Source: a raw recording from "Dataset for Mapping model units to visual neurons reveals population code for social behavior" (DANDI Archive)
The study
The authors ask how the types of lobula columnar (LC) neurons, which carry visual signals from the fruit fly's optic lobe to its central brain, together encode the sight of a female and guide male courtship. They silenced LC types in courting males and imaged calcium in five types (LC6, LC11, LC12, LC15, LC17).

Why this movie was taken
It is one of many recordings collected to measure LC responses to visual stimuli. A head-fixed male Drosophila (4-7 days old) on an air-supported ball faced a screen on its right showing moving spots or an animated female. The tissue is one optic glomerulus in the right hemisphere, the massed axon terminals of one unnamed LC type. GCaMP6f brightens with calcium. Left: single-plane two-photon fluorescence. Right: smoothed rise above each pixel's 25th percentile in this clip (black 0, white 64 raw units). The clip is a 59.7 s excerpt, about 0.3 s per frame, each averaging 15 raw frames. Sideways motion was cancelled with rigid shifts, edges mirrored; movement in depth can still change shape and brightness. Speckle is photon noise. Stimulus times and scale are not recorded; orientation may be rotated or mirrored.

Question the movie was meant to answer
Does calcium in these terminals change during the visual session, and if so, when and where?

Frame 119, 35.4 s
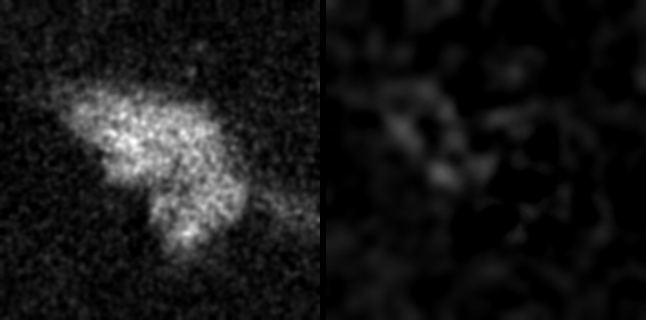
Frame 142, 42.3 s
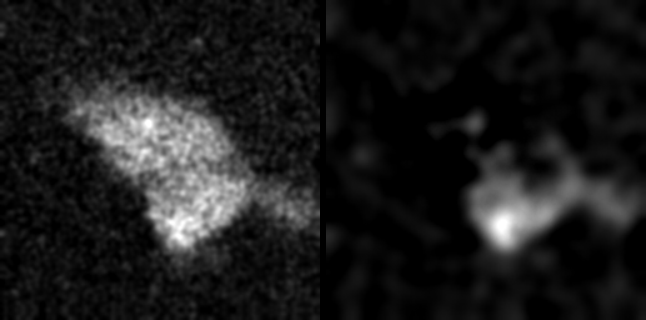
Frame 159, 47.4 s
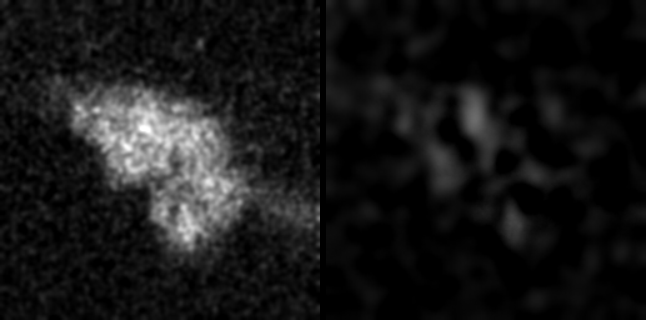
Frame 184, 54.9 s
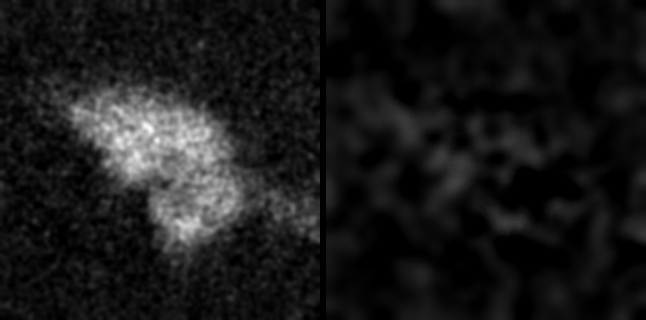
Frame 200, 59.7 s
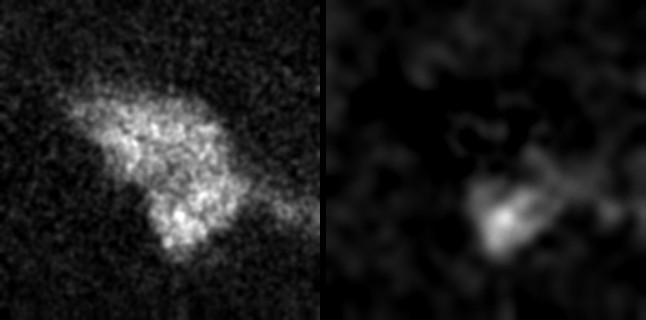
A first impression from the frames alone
Two background drops coincide with two candidate calcium rises and may record missing stimulus times. Seen: the field outside the tissue is already darker at 49.2 s and lies at a floor from 49.5 to 51.0 s. It falls again from 55.2 s to a floor by 56.1 s and returns abruptly at 57.3 s. Upper arm brightening at 49.8-50.4 s and 55.8-56.4 s falls inside these two drops, and both rises fade while the floor is constant. Inference: the background includes stray screen light, so the drops may mark dark or expanding objects, with LC terminals responding to them. Established: some LC types respond to dark looming objects. The candidate rises at 0.9 and 32.1 s have no such drop, so dimming is not the only possible trigger.

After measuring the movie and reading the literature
Stray screen light may mark dark disc times
The empty background of this fly-brain movie darkens twice for about two seconds, most likely because a large dark disc on the fly's screen cut stray light into the microscope, but whether the visual nerve terminals respond is fairly convincing for only one of the two.

The first reader saw the empty field around a fly's visual terminals darken twice, and proposed that dark or growing objects on the screen had cut stray light and excited the terminals. The darkening is confirmed; leaked screen light is likely; the terminal response is only partly shown. No stimulus log, whole-session trace or separate loom and dimming test was available.

Both of 2 drops are large against a steady background of 14.9 +/- 0.9 grey. The first is a step of about 2 s, the second a ramp of about 1 s followed by a floor of about 1 s. The display clips the floor. Averaging 15 raw frames can blur edges within 0.3 s but cannot make 2-s drops; one fixed background was subtracted; the minute-long excerpt limits the number of events.

Drops occur in 4 of the 5 other movies, clearly in 3, and last about 2 s in each clear one. In rec_16055784 the light loss is equal at all tissue brightness levels, which excludes laser or gain change there; the main movie alone cannot decide this, and an electronic offset would also be additive. Shapes match the paper's discs on grey, but only 1 of 5 ramps clearly selects a speed, and the paired 6.0-s spacing is not explained.

In this movie the upper arm rises and fades at both drops. After adding back about 12 raw units the peaks are 10% and 23%, with p 0.19 and 0.025 against circular shifts, 0.07 jointly. Without the correction they are -1% and +11% against the pre-drop level, neither unusual. Both exceed an image-shape prediction by 7 raw or more (SD 2.2), but movement in depth cannot be fully removed. Over 8 drops in 5 flies, 6 show a rise, from 3 flies, and 3 of 8 reach p<0.05 alone. The pooled p is 0.0014, but 0.051 without the strongest fly; two flies show no clear response. Many rises occur without a drop. Peaks follow faster and slower ramps at 0.9 and 1.8 s, which hints at expansion; dimming is untested.

The expected biology is in the source paper, whose captions show LC responses to enlarging spots, and in PMC5293491, where LC6 responds to dark looms. Light contamination is a familiar problem (PMC7515906). What remains new is modest: these raw files may carry a record of large dark discs.

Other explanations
1. Laser power or detector gain: about 3%. Excluded in 16055784 and disfavoured in 16055764; main movie alone not decisive.
2. Electronic offset: about 5%. Also additive, so no slope test excludes it; does not explain disc-like ramps and about 2-s lengths in 4 movies.
3. Processing (averaging, clipping, excerpting): about 1% for the drops.
4. Tissue rise is movement or focus: about 15% for drop 2, more for drop 1. The lower lobe changes at the drops (104 to 84 grey at frames 184-185). Shape controls leave a residual, but no depth reference exists; in 16055784 and 16055774 shape predicted nothing (CV R2 below 0), so the control is uninformative there.
5. Tissue rise made by the correction: real for amplitude, mainly drop 1. The uncorrected bump within the constant floor is not made this way.
6. Chance overlap: p 0.19 for drop 1, 0.025 for drop 2, 0.07 jointly.
7. Uniform dimming rather than growth: about 25%, not excluded.

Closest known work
Nearest: PMC11136655 (opened): same recordings, same enlarging-disc stimuli, LC responses plotted; the passages read do not report background drops or use them for timing. PMC5293491 (passages opened): LC6 and LC16 respond to dark looms, with luminance-matched controls; slower stimuli. PMC7744102 (passages opened): LC6 downstream cells, dark discs at constant velocity, luminance-matched control. PMC7515906 (passages opened): filters to limit contamination of the calcium signal by visual stimuli. PMC9041195 (abstract only): crosstalk of stimulation light and detection. One search for bleed-through used to recover timing found nothing matching. Left as new: only that these raw files may carry such a record.

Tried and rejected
Main-movie slope test as proof against gain: rejected, since ordinary frame pairs give slope SD 0.106. Pixel-wise edge slopes in a check ran from -0.22 to +0.17 over 11 edges, 5 with absolute value of 0.05 or less. Independent random-window p (below 1e-4, rank 2e-4): replaced by circular shifts, which keep autocorrelation. Growth speed from clipped ramps: mostly not identifiable; 16055764's best fit is 10 deg/s with an implausible amplitude. Drops as the main trigger of rises: the largest rise in 16055780, 16055784 and 16055774 has no drop, nor do those at 0.9 and 32.1 s here. Paper's 400-ms blank does not obviously give the 6.0-s spacing of the paired drops in the main movie and 16055764.

